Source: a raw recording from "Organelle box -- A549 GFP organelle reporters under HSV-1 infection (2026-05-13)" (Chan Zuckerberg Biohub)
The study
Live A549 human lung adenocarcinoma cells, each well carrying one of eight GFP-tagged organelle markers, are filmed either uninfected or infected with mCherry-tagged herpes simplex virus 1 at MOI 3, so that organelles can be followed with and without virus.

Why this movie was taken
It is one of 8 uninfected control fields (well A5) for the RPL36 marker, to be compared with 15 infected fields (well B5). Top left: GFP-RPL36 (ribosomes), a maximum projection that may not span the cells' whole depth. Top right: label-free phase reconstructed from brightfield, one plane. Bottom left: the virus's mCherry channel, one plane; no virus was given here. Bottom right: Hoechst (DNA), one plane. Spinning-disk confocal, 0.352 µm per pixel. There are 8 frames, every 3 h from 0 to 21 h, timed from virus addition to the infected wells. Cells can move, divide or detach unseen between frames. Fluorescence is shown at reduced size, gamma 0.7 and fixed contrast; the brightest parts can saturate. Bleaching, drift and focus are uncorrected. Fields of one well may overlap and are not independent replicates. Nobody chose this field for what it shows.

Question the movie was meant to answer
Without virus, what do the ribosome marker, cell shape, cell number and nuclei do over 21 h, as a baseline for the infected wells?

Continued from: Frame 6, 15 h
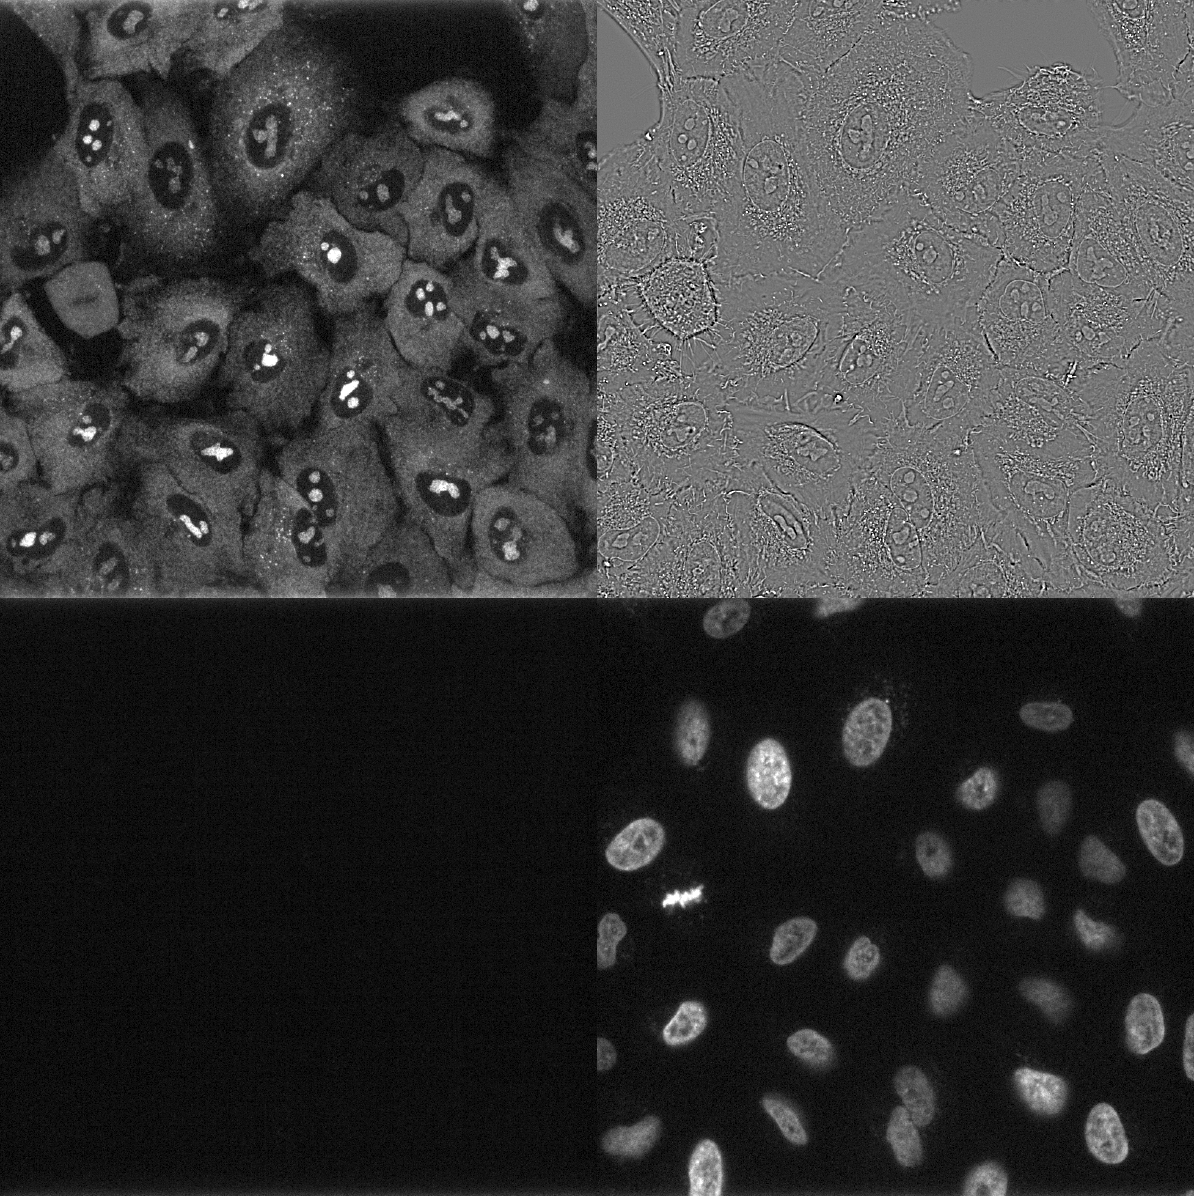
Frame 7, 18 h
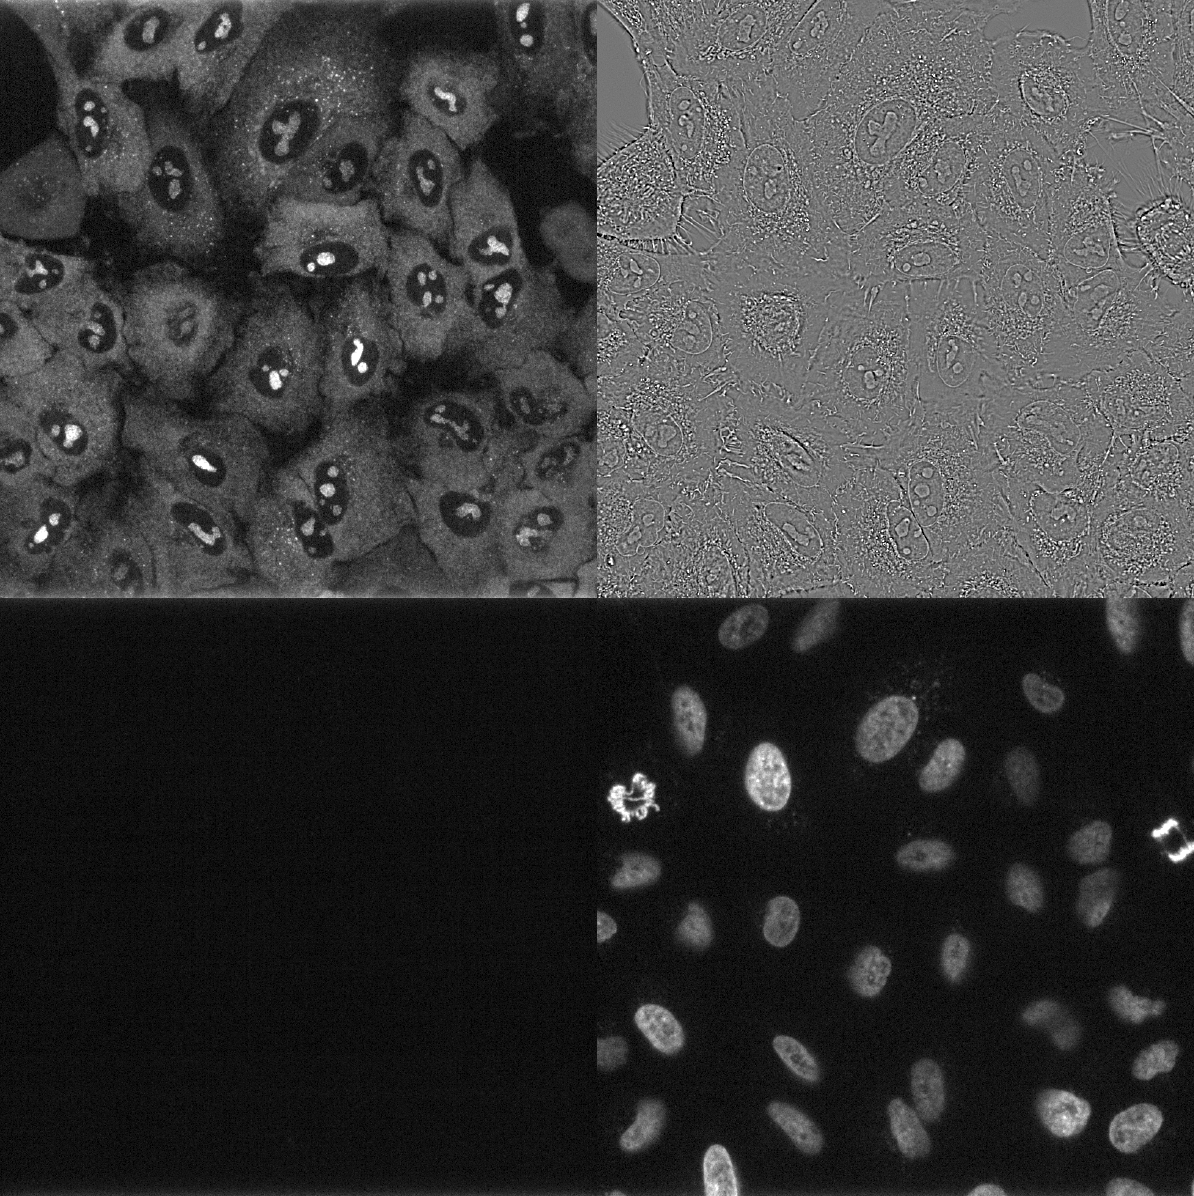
The uninfected cells are still dividing at 18 h. The metaphase cell on the left has most likely completed division: two smaller nuclei now lie on either side of where its plate was, each with GFP-RPL36 back in nucleoli.

The neighbouring cell just above, which had a large interphase nucleus with nucleoli at 15 h, has probably entered prometaphase. Its condensed chromosomes form an open ring, as when spindle microtubules arrange them around the forming spindle, and GFP-RPL36 is diffuse. At the right edge, a cell rounded up on long retraction fibres is in anaphase: two parallel chromosome plates lie about 10 µm apart, joined by thin strands that are probably trailing arms or chromatin bridges. In the left-centre, a third cell is rounding while its nucleoli turn faint and blurred but its chromatin stays uncondensed, so it is probably in late G2 or earliest prophase.

At lower right, a large nucleus has given way to two smaller, irregular ones, each with about half its Hoechst signal and with faint, broken-up nucleoli, so they are probably newborn sisters; one ends in a narrow tail. About 37 nuclei or chromosome sets are in view. Other interphase cells keep their nucleolar GFP-RPL36, and mCherry stays empty.

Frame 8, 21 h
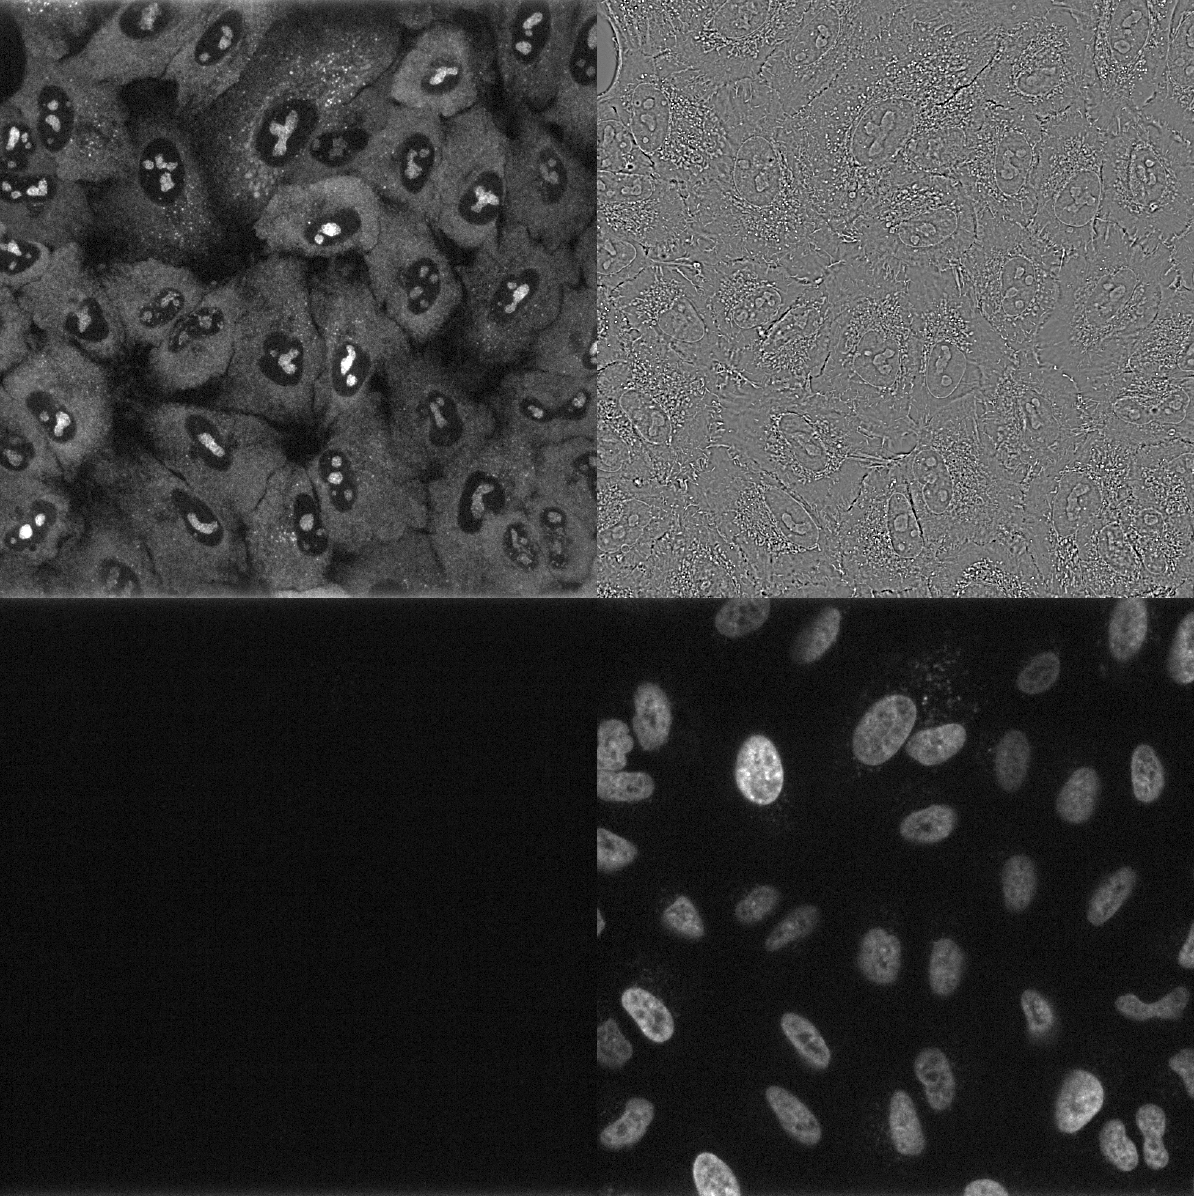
Every cell caught preparing for or in mitosis at 18 h appears to have finished, and no condensed chromosomes remain in view. The prometaphase cell at the left edge has become two closely apposed nuclei, and the anaphase cell at the right edge has been replaced by a spread cell, probably one daughter; its sister is not securely identified. In the left-centre, the rounding cell with fading nucleoli has given way to two cells with small, dim nuclei, which supports late G2 or prophase at 18 h. Another pair at lower right also came from a nucleus that was single at 18 h, though one of the two is constricted.

All these presumed daughters again concentrate GFP-RPL36 in nucleoli. Nearby, the tailed nucleus of the presumed newborn pair at 18 h has drawn out into a dumbbell with nucleolar signal in both lobes. Since it was already misshapen when newly formed, its shape may date from mitotic exit, though crowding could have stretched it further.

About 40 nuclei are at least partly in view, against about 19 at 0 h, through division plus edge entry, and the layer is nearly confluent. The baseline is thus growth with stable interphase nucleoli, briefly dispersed in mitosis; mCherry stays empty.

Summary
These uninfected A549 cells kept GFP-RPL36 in nucleoli and cytoplasm while they migrated and multiplied. From other work, large-subunit proteins are imported into nucleoli, built into 60S subunits and exported, and unassembled copies are degraded in the nucleoplasm (PMC1885954); GFP-RPL36 fits this, filling the cytoplasm and concentrating in nucleoli within an otherwise dark nucleoplasm. At 0 h, about 19 interphase nuclei lay in spread cells with open ground between them. A probable division appeared by 3 h, migration dominated to 6 h, and mitoses or probable new daughter pairs appeared at every frame from 9 h. The 15 h metaphase cell is the clearest: it rounded up, condensed its chromosomes into a plate and lost nucleolar GFP-RPL36. Mitotic cells at 9 and 18 h did the same, and presumed daughters had nucleolar signal again within one 3 h interval, at first often in faint fragments. In other cells, halted rRNA synthesis and nuclear envelope breakdown explain the loss (PMC3347620). By 21 h about 40 nuclei were in view, the layer was nearly confluent, and no condensed chromosomes remained.

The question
The movie answers clearly for localisation and cell behaviour, partly for numbers. Interphase cells keep GFP-RPL36 in nucleoli and cytoplasm at every frame; it fades from nucleoli as cells near division and is dispersed in mitosis (9, 15, 18 h). Cells stay adherent, rounding up for mitosis, and pack together: ground without cells falls from roughly two fifths of the field to a few percent. Nuclei remain mostly smooth ovals, with smaller ones after division and some clefts or constrictions. Nuclei in view rise from about 19 to 40, but edge entry prevents a true growth rate. Perinuclear cytoplasmic GFP-RPL36 falls by about a fifth over 21 h, as in a second uninfected field of this well, while the same measure fell about fourfold in one infected field. Bleaching is uncorrected, so the cause of the small control decline is unresolved. The nucleolar-to-cytoplasmic ratio shows no steady trend. The mCherry channel stays at background. This is one field of one well.

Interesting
Two large cells near the top probably never divide. In one, the nucleus enlarges from about 320 to 410 µm² while GFP puncta and Hoechst specks surround it, yet its Hoechst signal does not rise; the other keeps by far the brightest interphase nucleus in most frames. They may be polyploid, arrested or senescent, with puncta marking lysosomes or ribophagy. Persistence is likely, the cause a guess, and single-plane Hoechst is not DNA content. Test with DNA content, EdU, β-galactosidase, and LAMP1 with unlabelled controls for autofluorescence.

Three indented nuclei (0, 9 and 12 h) were each probably replaced by a pair within the next 3 h. The infold might be a sign of approaching division, perhaps from centrosomes and dynein pulling on the envelope. Confidence is low: another indented nucleus, at lower left, stayed single from 12 to 21 h. Test with minute-scale lamin and centrosome imaging.

At 21 h, a dumbbell nucleus near the right edge carries nucleolar signal in both lobes. It most likely descends from a presumed newborn nucleus that already had a tail at 18 h, and not from the strand-joined anaphase, which lay more than 50 µm away. Imperfect chromosome separation or uneven nuclear re-formation could have shaped it, and crowding could have added to it. Confidence is moderate for the origin, low for the cause. Test with minute-scale H2B imaging, lamin staining and z-stacks.

